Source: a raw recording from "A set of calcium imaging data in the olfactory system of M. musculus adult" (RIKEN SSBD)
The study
In vivo two-photon GCaMP imaging of the adult mouse olfactory system, from sensory neurons to mitral/tufted (M/T) cells. The collection compares activity during nasal airflow (natural breathing, artificial sniffing or continuous flow) and during odors at several dilutions.

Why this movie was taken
It is trial 1 at airflow rate 300 (probably mL/min) in field posterior4, one of a series with repeated trials at rates 50, 100 and 300. It shows M/T cell dendrites in olfactory bulb glomeruli; GCaMP (variant not recorded) brightens when calcium rises. Both panels show the same 509 x 509 µm field, 1.99 µm per pixel. Left: fluorescence in gray, fixed contrast, gamma 0.8, lightly smoothed. Right: dF/F against the 0-9 s mean, 4 µm Gaussian blur, detector offset not subtracted; black no change, red +30%, yellow +80%, white +150% or more, blue -25%, cyan -50%. 104 frames, 0.429 s apart, 3-frame running mean, 0.0-44.2 s of a 45 s recording. Stimulus times are not recorded; onset near 13 s is only inferred from sampled trials, and the offset is unknown. No motion or bleaching correction. Sniffs are not resolved; fast flicker or banding may be aliasing.

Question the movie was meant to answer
Does M/T dendrite fluorescence change during nasal airflow at this rate, and if so when, in which direction and in which parts of the field?

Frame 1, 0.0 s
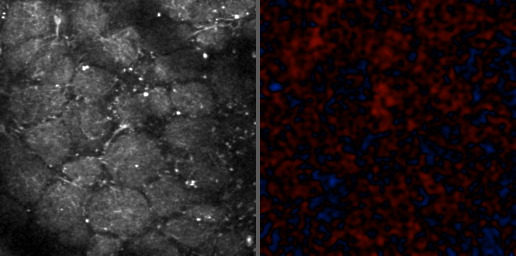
The field is the glomerular layer of the olfactory bulb, where GCaMP reports calcium in the apical dendritic tufts of mitral and tufted cells. Each tuft arborises inside one glomerulus, so the packed, rounded territories, roughly 50-125 µm across, are separate neuropil units divided by darker borders that probably hold periglomerular cells, glia and vessels. The bright strands running between them are probably dendrite shafts, while the small intense spots are of uncertain origin.

From other work, each glomerulus collects axons from sensory neurons expressing one receptor type. These axons release glutamate onto the tufts, and the resulting depolarisation lets calcium in, while periglomerular and short-axon cells can inhibit the same circuit. Many sensory neurons also respond to mechanical force, so airflow without added odor can drive some glomeruli. The experiment asks which tufts gain or lose calcium when air is moved through the nose at this rate.

For now the tufts appear to be at rest. Their steady fluorescence outlines the glomeruli, and dF/F is a weak mosaic of small rises and falls, with no glomerulus standing out as a whole. The slightly coherent patches may be spontaneous or breathing-related activity, but at this amplitude noise explains them equally well.

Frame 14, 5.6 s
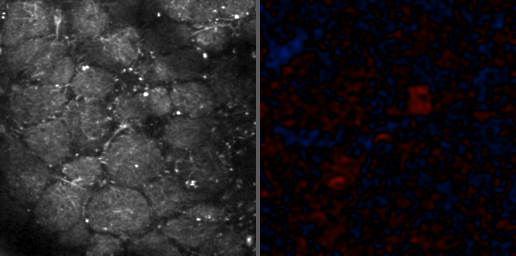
The tufts are still in their pre-stimulus state, but individual glomeruli now drift weakly up and down on their own schedules. A glomerulus in the upper left sits slightly above its mean from 0.9 to 2.6 s, then slightly below it from 3.9 to 5.6 s. The lower-left glomeruli dip around 1.7 s and recover, and by 5.6 s one small central glomerulus has risen as a whole. Because these changes fill glomerular outlines, they weaken my earlier view that noise explains the patches equally well.

M/T cells of one glomerulus share sensory input and are coupled, so their tufts would be expected to fluctuate together. The drive is probably spontaneous or breathing-related input, with fast breathing possibly aliased into these slow swings. All remain small, and the field does not move together.

The thin crescents along bright dendrite shafts could be calcium inside those dendrites or a slight change in depth. The field has not moved sideways by more than about 0.1 µm, so lateral tissue movement is a poor explanation for them.

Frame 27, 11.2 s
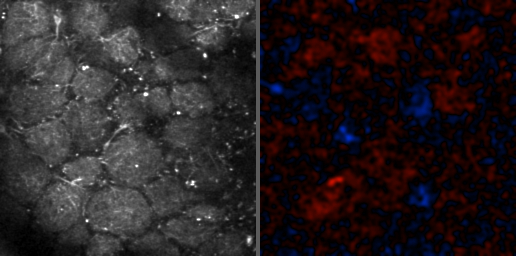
Before the inferred airflow onset, tufts are still switching activity glomerulus by glomerulus, now in episodes lasting several seconds. In the lower-left glomerulus calcium rises by 7.3 s, is strongest around 9.4-10.3 s and is subsiding at 11.2 s. The small central glomerulus that was up at 5.6 s has fallen below its mean by 7.3 s and is clearly low at 11.2 s, while its immediate neighbour is raised. An upper glomerulus moves from a dip at 6.4-7.3 s to a rise at 11.2 s.

Opposite signs in adjoining glomeruli argue against a shared cause such as whole-field brightening. Separate receptor-specific input, perhaps with inhibition between glomeruli, would fit, but inhibition is not measured here.

A patch smaller than its glomerulus stays low from 6.4 s, and another appears by 10.3 s. These could be a subset of dendrites losing calcium or a slight focus shift. The brighter streak on the lower-left shaft has the same ambiguity. Such swings set the background any airflow response must exceed.

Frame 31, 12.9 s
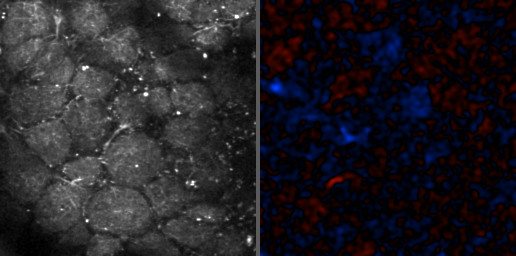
The tufts are mostly falling quiet, with no response shared across glomeruli just before the inferred onset. The upper glomerulus that was raised at 11.2 s has lost that rise by 11.6 s and is below its mean from 12.0 s. The lower-left glomerulus and the large central one fade toward baseline, as does the raised neighbour of the small central glomerulus, which itself stays low. One upper-left territory does the opposite, going from patchily low to weakly raised by 12.9 s.

Probably bursts of receptor input have ended and calcium is being cleared. A dip below the mean need not be inhibition, because the reference period already contains spontaneous activity.

The patch that had been low since 6.4 s, in the glomerulus right of the large oval, is back near its mean by 12.9 s, so it may have been real activity. The patch that appeared by 10.3 s does not recover: it is now a forked wedge in a central-left glomerulus, about 15% below its mean at its core. The bright crescent lengthens along a shaft and glomerular border. Both outline anatomy, and the field has not moved sideways by more than about 0.1 µm, so either a slight change in depth or calcium in those dendrites could produce them.

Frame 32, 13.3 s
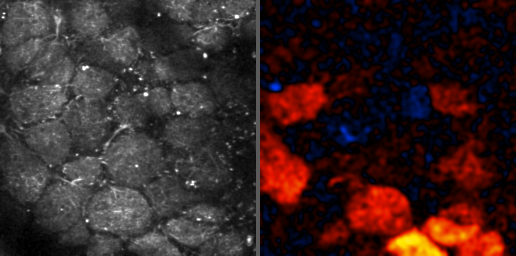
A selected set of tufts has switched on together, the first synchronous response in this movie. Within one frame step calcium jumps far beyond the earlier drifts. It is strongest in the glomeruli along the lower right edge, roughly +70-80% in one, and clear in the large lower oval and two left-hand glomeruli, at about +20-30%. Weaker rises appear on the right, including the neighbour of the small central glomerulus. That small glomerulus stays low, and the upper territories and most of the large central one barely change.

The timing fits the inferred airflow onset, and the same glomeruli switch on in the same frame in three repeat trials, which ties the response to the stimulus schedule. Airflow probably drives a sudden volley from sensory neurons of certain receptor types, by mechanical force or trace odor, which depolarises their target tufts. In rats, deodorised air drawn through the nose alone also patterned M/T firing (PMC3027679). Whole glomeruli brighten, with dendritic strands standing out inside and quiet neighbours beside them, so movement or global brightening is unlikely. Frame averaging blurs the exact onset and dilutes the first amplitude.

The forked wedge and shaft crescent persist largely unchanged through this step, so neither is part of the response; whether they are dendritic calcium or a slight depth change stays open.

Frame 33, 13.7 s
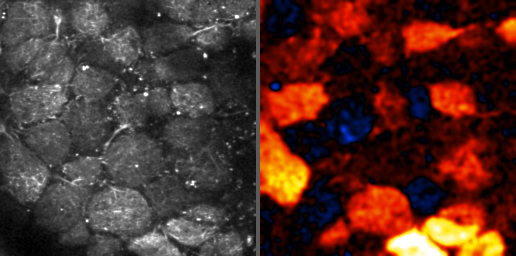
The airflow response is recruiting more tufts, while some neighbouring glomeruli begin to lose calcium. One lower-right glomerulus reaches about +140% and the lower-left one about +70%. Because each frame averages three scans, a sudden step in calcium would appear as just such a ramp, so these tufts may already be near their full level. Upper glomeruli that were silent at 13.3 s join abruptly, most strongly at the upper right. They may respond later, but if the slow scan runs downward, an onset mid-frame would produce the same delay. A thin process, probably a neurite, also brightens beside the responding right-hand glomerulus.

Fresh dips of only a few percent fill whole glomeruli: one bordering the large lower oval, another near the lower left, and one in the upper-left corner. Their arrival with the excitation ties them to airflow better than the earlier drifts could. Lateral inhibition through periglomerular or short-axon cells would do this, but so would a fall in ongoing sensory input. In other work, calcium decreases in M/T tufts nearly always came with reduced glutamate release onto the same glomerulus (PMC8059884), which favours lost input.

The forked wedge now lies within a broadly dimmed glomerulus, so a small shift does not explain all of that decrease.

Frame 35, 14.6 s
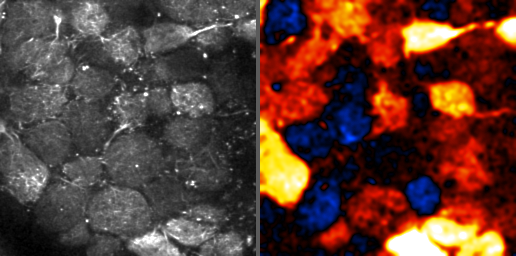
The responding tufts now split into sustained and transient groups. The leftmost lower-right tuft is at the +150% display ceiling and the upper-right one reaches about +130%. Much of their apparent climb is the frame average catching up with an abrupt step, so calcium there is better read as having jumped and held. The large lower oval and the upper of the two early left-hand glomeruli hold until 14.2 s, then fall clearly by 14.6 s. A middle lower-right glomerulus, which had reached about +120%, is also past its peak. Because glomeruli rise and fall at once, whole-field brightening cannot explain this. Probably some receptor inputs adapt within about a second or are curbed by feedback inhibition, while others keep firing.

The shaft reaching the upper-right glomerulus brightens with its tuft, and so does a patch at the shaft's other end, at the field edge. Depolarisation has probably spread through an M/T dendrite, though the frames do not show which tuft it belongs to. The thin process beside the right-hand glomerulus also strengthens.

The dips deepen to about -10% or lower beside the oval and at the lower left, and spread among central-left glomeruli, so the loss of calcium is a real part of the response. Yet the small central glomerulus recovers slightly while both flanking neighbours rise, so it does not simply track neighbours' activity.

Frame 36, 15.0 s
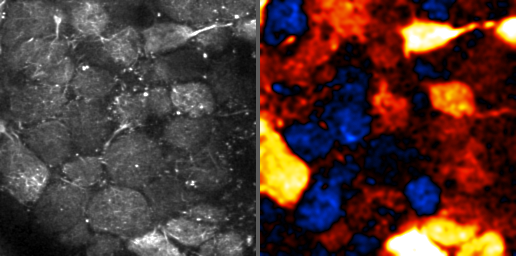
The airflow response has passed its broadest extent and is narrowing to a few persistently driven tufts. Calcium falls quickly in the upper of the two early left-hand glomeruli and in the upper-left territories, and the large lower oval is now close to baseline. The upper-right tuft and its shaft hold, the tuft at about +130%, and the leftmost lower-right glomerulus stays at the display ceiling, while the lower-left glomerulus eases slightly. The leftmost tuft's lower-right neighbours, which had been as strongly excited as the lower-left one, fall much faster, one from about +110% to +75%. Persistence therefore depends on each glomerulus's own drive rather than on how strongly it first responded. Transient inputs have probably adapted or been curbed by feedback inhibition, letting clearance overtake calcium entry. Airflow may still be on, so this need not mark its offset.

Low calcium fills more of the central-left and lower-left glomeruli and just reaches, at a few percent, the upper part of the large central one, which had barely responded. Growing lateral inhibition would fit, as would loss of ongoing input. A uniform dimming is less likely, because the glomerulus just right of the central-left group fades much less than the left-hand one.

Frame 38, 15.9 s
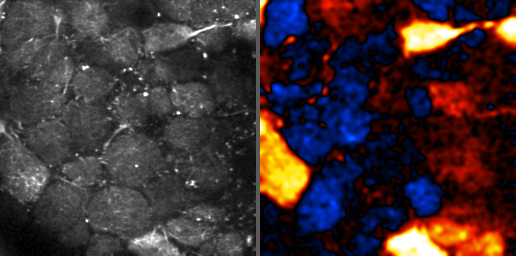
The airflow response is collapsing onto a few strongly driven tufts, while the weakly excited ones lose calcium. The upper-left territories, still raised at 15.0 s, are patchy by 15.4 s and mostly slightly below their reference mean at 15.9 s. The right-hand glomerulus falls by roughly half. The upper-right tuft with its shaft and the leftmost lower-right tuft stay near or above the +150% display ceiling, which could hide a slow decline. The lower-left tuft eases only slightly.

Brief input followed by adaptation would explain the fading, but falling below the mean requires something more, either inhibition outlasting the excitation or loss of ongoing input. The earlier dips barely deepen, so low calcium is spreading mainly through newly faded tufts.

The small central glomerulus dips again as its right-hand neighbour fades, so suppression still does not track that neighbour's activity. The glomerulus right of the central-left group has now also faded to near baseline, weakening my use of it against uniform dimming; the sustained tufts remain the better evidence.

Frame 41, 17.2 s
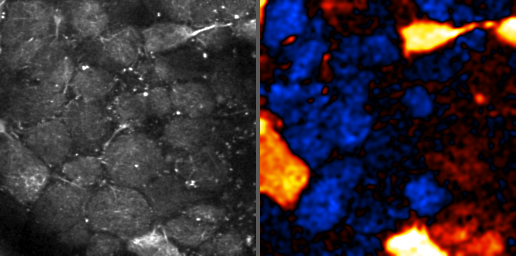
Airflow-driven calcium is now held mainly in two tufts, while the rest of the excited group winds down at different rates. The right-hand glomerulus falls almost to baseline by 16.7 s, and the thin process beside it fades too. The lower-left tuft, which had barely eased before, slips to roughly +60%, and the companions of the leftmost lower-right tuft also decline. That leftmost tuft stays at the display ceiling. The upper-right tuft with its shaft dims only slightly. Since other tufts clear within about a second, slow GCaMP decay alone is unlikely to sustain these two; they probably still receive strong input.

Low calcium fills the upper-left territories more evenly, but the dip beside the large lower oval stays almost unchanged as nearby lower-right tufts fade. Suppression therefore outlasts much of the excitation, consistent with inhibition driven by the remaining active glomeruli or continued loss of ongoing input.

A tiny spot at the right-hand glomerulus's edge brightens from 16.3 s and persists, perhaps a local neurite or a structure entering focus.

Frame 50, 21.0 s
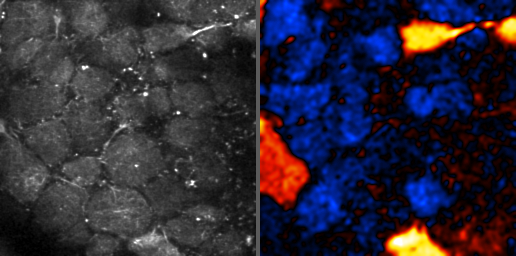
The airflow response has entered a slow decline, with the three remaining strong tufts losing calcium gradually over several seconds. The leftmost lower-right tuft finally drops below the display ceiling across much of its area, the upper-right tuft with its shaft eases, the tuft to roughly +85-90%, and the lower-left tuft slips toward +35-40%. The other lower-right tufts fade almost to baseline. This decay is far slower than the clearance seen earlier in transient tufts, so the sensory drive is probably adapting gradually rather than ending. Nothing here resembles a synchronous switch-off, so airflow may well still be on.

Low calcium persists and still spreads. The right-hand neighbour of the small central glomerulus sinks below its mean by about 18.9 s and stays there, and a glomerulus left of the upper-right tuft deepens from about -11% to -19%. The lower-left dip hardly changes at about -15%, and the glomerulus right of the central-left group stays near baseline. These separate time courses argue against bleaching or uniform dimming alone. Because new dips form while excitation wanes, persistent inhibition or reduced ongoing input fits better than suppression scaling with summed excitation.

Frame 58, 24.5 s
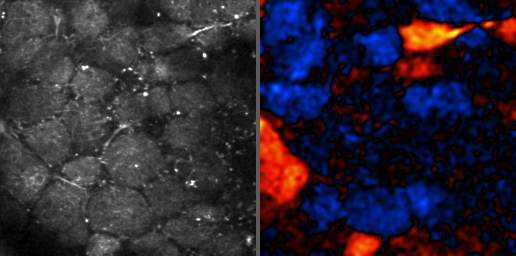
The tufts abruptly reorganise their activity from about 23.2 s, making this the probable airflow offset, roughly 10 s after the inferred onset. The same switch falls at the same time in three repeat trials, so it is imposed by the stimulus rather than arising by chance. Until then the slow decline had almost stalled. The leftmost lower-right tuft then collapses from above +100% at 22.7 s to about +60% at 23.6 s, +25% at 24.0 s and near baseline at 24.5 s. This is much faster than its earlier decay, so its sensory drive probably stopped rather than adapted further. The upper-right tuft also starts falling faster, but more slowly than its shaft and the bright patch at the shaft's far end. The lower-left tuft holds near +30-40%, so input or circuit activity outlasts the switch there.

Two other tufts gain calcium at the same time, one at the bottom edge beside the collapsing tuft, already about +45%, and one just below the upper-right tuft. Central-left dips recover toward baseline, while the large lower oval falls further below its mean. Release from inhibition could explain the recovery and perhaps the new rises, though receptors responding to airflow ending would also fit the rises. These simultaneous opposite changes inside glomerular outlines make movement unlikely.

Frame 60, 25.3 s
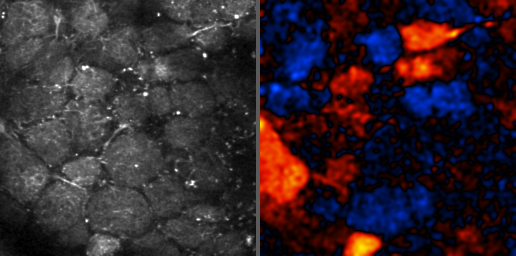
The tufts are now showing a second, smaller wave of calcium, supporting a change of drive at about 23.2 s. Several central-left glomeruli that had been low during airflow do not stop at baseline: by 24.9 s they are above it, and at 25.3 s one averages just over +20%. The small bright glomerulus beside the lower-left shaft rises too. The same glomeruli overshoot on the same schedule in three repeat trials, so this is an after-response to the switch and not chance activity. Release from inhibition could let ongoing input excite these tufts again, but overshooting the mean probably requires rebound, resumed breathing-related input or receptors responding to airflow ending. Rebound has a known route: GABA and dopamine from short-axon cells inhibit external tufted cells, then boost their rebound firing (PMC7304284).

The bottom-edge tuft and the one below the upper-right tuft keep climbing, while the upper-right tuft continues to fade. Its shaft has dropped to about a quarter of its level during airflow, whereas the tuft keeps about half. The lower-left tuft holds its level.

Recovery is selective: the large lower oval and the right-hand neighbour of the small central glomerulus remain low, so one global release cannot explain everything. The lower-left shaft brightens with the adjoining tuft, suggesting shared calcium entry, although a slight shift remains possible.

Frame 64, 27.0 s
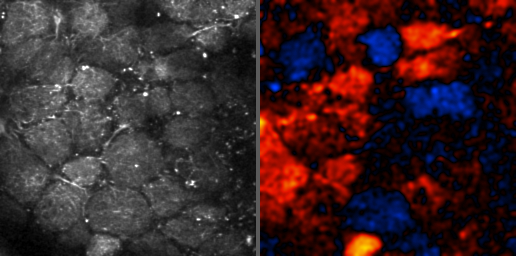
The second wave is spreading through the left half of the bulb field, with tufts recruited gradually over about 2 s rather than in one step as at airflow onset. The brightest central-left tuft climbs to about +30%, and the glomerulus to its left passes from below its mean through baseline at 26.2 s to about +10% at 27.0 s. The upper-left dips shrink, and the glomerulus right of the large lower oval also recovers and turns weakly positive. Three repeat trials recruit these glomeruli in the same order, so the delays belong to the circuit's recovery from airflow. Inhibition wearing off at different rates, return of ongoing or breathing-related input, or slow rebound could each set them.

The tuft below the upper-right one is past its peak, while the upper-right tuft itself holds near +35%. The lower-left tuft finally eases, and the bottom-edge tuft peaks near +70% around 26.2 s and begins to fall, so those responses are no longer building. The large oval, the small central glomerulus's right-hand neighbour and the glomerulus left of the upper-right tuft stay low, so recovery remains glomerulus-specific.

Strands between the central-left glomeruli brighten more than the surrounding neuropil. They may be active dendrites, but sharper fibres also allow a slight focus shift, and the field now sits about half a micrometre from its starting position.

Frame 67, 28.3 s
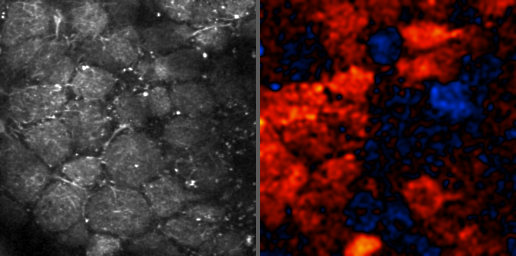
Calcium is still recovering glomerulus by glomerulus, and the second wave now fills tufts it had barely reached. The leftmost central-left glomerulus changes most: at 27.0 s it was only weakly raised, with strands standing out, but by 28.3 s its interior has climbed to roughly +25%. The neuropil between the strands has joined in, which weakens the focus-shift explanation I raised at 27.0 s and favours real calcium entry. The glomerulus right of the large lower oval also rises, to about +15-20%, more at its rim than in its core.

Low-calcium units are being released at different rates. The upper-left dip nears baseline, the oval's dip breaks up, and the small central glomerulus recovers while its right-hand neighbour stays low. Adjacent units parting this way suggests that each glomerulus's own input or local inhibition sets the timing.

Meanwhile the upper-right and lower-left tufts ease slightly and the bottom-edge tuft falls to about +50%. The responses that outlasted or began at the switch are therefore probably waning as slow rebound or returning input lifts the others.

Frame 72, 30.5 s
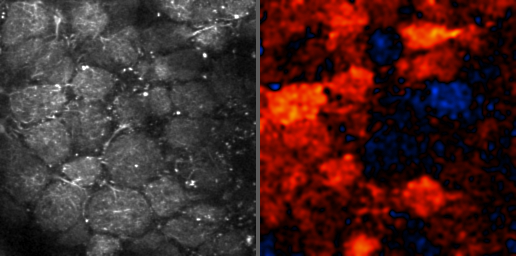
The second wave is turning into an uneven, glomerulus-by-glomerulus pattern. The leftmost central-left tuft climbs to roughly +33% by 29.2 s and +40% by 30.5 s, with brighter spots near +50%, so calcium entry still exceeds clearance there but by less. The glomerulus just below it strengthens as a whole only by 30.0-30.5 s. Meanwhile the lower-left tuft keeps losing calcium, and the bottom-edge tuft eases.

The upper-right tuft regains some calcium, from about +30% to just over +40% by 30.5 s, so I was wrong to expect its excitation simply to wane. Repeat trials do not share one such regain: this tuft wanders up or down by about ten points at different moments in each. Its reversal is therefore probably fluctuating ongoing or breathing-related input. The climb of the leftmost central-left tuft, by contrast, recurs in every repeat and belongs to the after-response to airflow.

The large lower oval loses its dip by 29.2-29.6 s and the upper-left territories turn weakly positive, so suppression, or missing input, is ending there too. Strands inside the oval brighten more than its neuropil, which could be dendritic calcium or a slight focus shift. The small central glomerulus's right-hand neighbour stays low, while the dip left of the upper-right tuft weakens.

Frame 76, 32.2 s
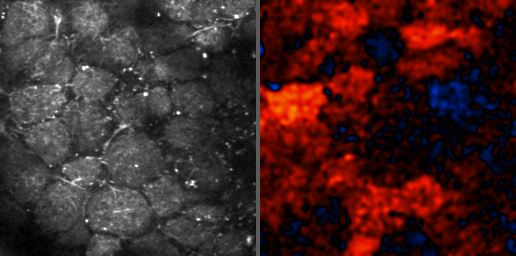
The tufts are still replacing one another glomerulus by glomerulus in the after-response to airflow. The large lower oval changes most: at 30.5 s mainly its strands stood out, but calcium rises across its interior from 31.3 s and averages about +20% by 32.2 s. Because the neuropil has now filled in, calcium entry explains the oval better than the slight focus shift I left open. In three repeat trials the oval climbs at this same late stage, so its rise is a slow consequence of the airflow period and not just resumed spontaneous input. The large central glomerulus loses its slight dip by about 31.3 s but stops near baseline, so release from suppression, or returning input, need not produce an overshoot.

Meanwhile the small bright glomerulus beside the lower-left shaft fades, leaving a streak and an edge spot that could be slight movement. The round glomerulus left of the oval loses a few percent and becomes patchy around its baseline, a change too small to show that the oval inhibits it. The glomerulus below the leftmost central-left tuft eases soon after joining, while that tuft holds near +40%, so its drive is probably sustained. The upper-right tuft's regained calcium wanes again, and the small central glomerulus's right-hand neighbour stays slightly low.

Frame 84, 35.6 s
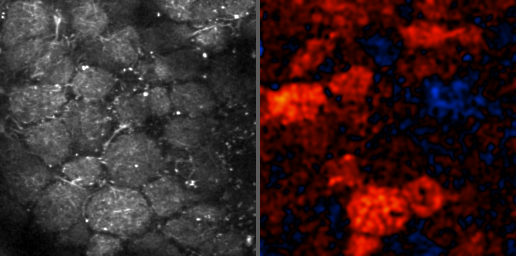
The tufts are settling into fewer, better separated active glomeruli as the diffuse part of the second wave fades. The large lower oval climbs to nearly +30% by about 33.5 s and then holds, so its calcium entry probably now almost balances clearance. The leftmost central-left tuft eases to just over +30%, while the glomerulus below it and the weakly raised lower-left neuropil sink toward baseline. The upper-right tuft, the one below it and the top-edge tuft left of them also decline. Some units hold while others fade, and three repeat trials show the same division, with the top-edge tuft falling at the same moment. A set of after-responses with a different duration in each glomerulus fits this better than one shared decaying rebound.

The glomerulus left of the upper-right tuft loses its dip around 33.5-33.9 s, then becomes slightly low again by 35.2 s. Swings of this few-percent size differ from trial to trial and resemble those before airflow, so they are probably fluctuating ongoing input. The round glomerulus left of the oval drifts around baseline and is no higher at 35.6 s than at 32.2 s, so its small fall neither supports nor excludes inhibition by the oval. Beyond the oval, its right-hand neighbour is active as a ring around a quieter core, perhaps reflecting different dendrites within one tuft, or slight focus change.

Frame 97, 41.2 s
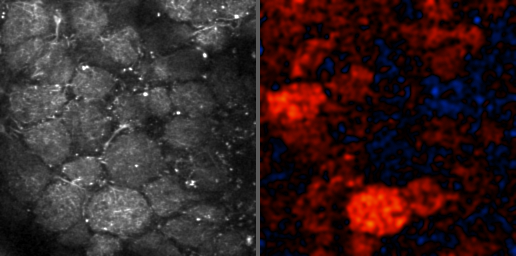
Activity is condensing into two persistently active tufts, the large lower oval and the leftmost central-left tuft. The oval climbs slightly, then holds near +33% through 41.2 s, and the other eases only a little, to about +27%, so both probably still receive steady input. The same two tufts stay raised at this stage in three repeat trials at this flow rate, but are near baseline in the single trials examined at rates 50 and 100. Their late activity is therefore probably a long after-effect of the stronger airflow. Their companions wind down: the central-left glomerulus to their right is patchy by 37.3 s, the small one beside the lower-left shaft fades, and the top-edge response thins.

The small central glomerulus's right-hand neighbour, low since about 18.9 s, loses most of its remaining dip between 37.3 and 38.6 s, then partly returns to it by 40.3 s. These steps are only a few percent and differ between trials, as fluctuating ongoing input would. The slow recovery beneath them recurs in the repeats, so lingering inhibition or slowly returning input after airflow remains plausible. The upper glomerulus left of the upper-right tuft also recovers by 37.3 s.

The oval's right-hand neighbour fills its quiet core by 38.6 s, then weakens by 41.2 s. The ring was therefore temporary, not a fixed silent subset of dendrites, though a slight focus change remains possible.

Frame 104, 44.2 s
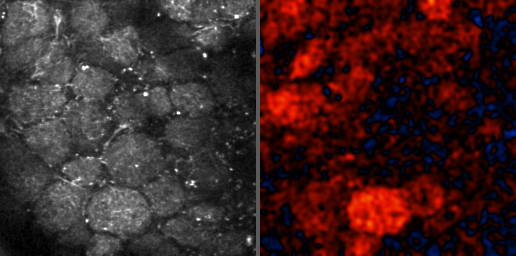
The tufts end the recording with two layers of activity, a lasting after-response to airflow and small glomerulus-by-glomerulus swings on top of it. The oval holds near +30% and the leftmost central-left tuft stays near +25%, levels also reached at the end of three repeat trials. The upper-left corner glomerulus rises to about +20% by 42.9 s and a top-edge tuft strengthens again. The small central glomerulus lifts briefly around 42.1-42.9 s, then its right-hand neighbour, low for most of the time since 18.9 s, turns weakly positive by 43.8-44.2 s. The large central glomerulus dips by a few percent and then clears by 43.3 s. These swings are about as large as those before airflow and do not recur at the same moments in repeats, so they are probably spontaneous or breathing-related input.

The elongated upper-left patch brightens beside a persistent low wedge, so a slight shift may contribute. The ring beside the oval returns from 42.1 s; I dismissed a distinct subset of dendrites too readily, though focus change remains possible.

Overall, the inferred airflow excited selected glomeruli strongly, lowered calcium in others, and was followed by a weaker, staggered and reproducible after-response.

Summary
Each glomerulus gathers sensory axons carrying one receptor type, which excite the tufts of its own M/T cells, while local interneurons can inhibit them. Before 13 s, tufts showed only weak, independent fluctuations. At 13.3-13.7 s, calcium stepped up in selected glomeruli, reaching +150% or more in the strongest by 14.2 s. Many then faded within about 2 s, while the upper-right, lower-left and leftmost lower-right tufts stayed raised, declining slowly to 23 s. Meanwhile, other glomeruli, and several that had just responded, fell below baseline. This probably reflects input adaptation combined with lateral inhibition or loss of ongoing input; in other work, such decreases usually accompanied reduced glutamate input (PMC8059884). From about 23.2 s, the lower-right tuft collapsed within roughly 1 s, suggesting airflow ended. By 24.9 s, low central-left tufts had recovered and overshot, and a weaker, staggered wave spread across the left half by 28.3 s. The large oval rose later and was still near +30% at 44.2 s. Three repeat trials show the same sequence in the same glomeruli.

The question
Yes, M/T dendrite fluorescence changes strongly. Rises begin at 13.3 s, matching the inferred onset, and are clearest at 13.7-14.6 s in lower-right, left-hand and upper-right glomeruli. Decreases occupy other glomeruli from 13.7 s and are widespread at 21.0 s. A probable offset change follows at 23.2-24.5 s, then late rises at 24.9-28.3 s and, in the oval, to about 34 s. The whole pattern repeats in three further trials at this rate (correlation about 0.99 during the response and 0.95 in the next 6 s), whereas the small swings before airflow and after about 30 s do not line up. The response is therefore tied to the trial schedule, and opposite changes within glomerular outlines rule out movement or bleaching as the main cause. However, stimulus times are unrecorded, no trial without flow was examined, trace odor cannot be separated from mechanical force, and the uncorrected detector offset makes percentages approximate.

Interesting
1. The large oval and the leftmost central-left glomerulus respond briefly at 13.3-14.2 s, fall below baseline, then become the most persistently active tufts late on. This repeats in three further trials. In one trial each at rates 50 and 100, the oval instead stays about +30-50% through most of the flow, and both tufts are near baseline late. Stronger flow may silence them and leave a rebound or slow recovery. More trials across rates with recorded valve timing, plus imaging of sensory axon terminals, would separate input from inhibition.

2. The right-hand glomerulus beside the small central one switches from excitation at 13.7 s to low calcium by 18.9 s, and stays mostly low long after the likely offset, as in the repeats. Feedback inhibition may outlast excitation, but lost breathing-related input is equally plausible. Respiration recording and local GABA receptor block would test this.

3. The upper-right tuft, its shaft and a bright patch at the field edge switch on together, but part at the offset. By 25.3 s the shaft and edge patch have fallen to about a quarter of their level or less, while the tuft keeps about half or more, in this trial and three repeats. The shaft may therefore belong to the edge patch rather than to the tuft it touches. Single-cell dye filling or a z-stack could trace it.

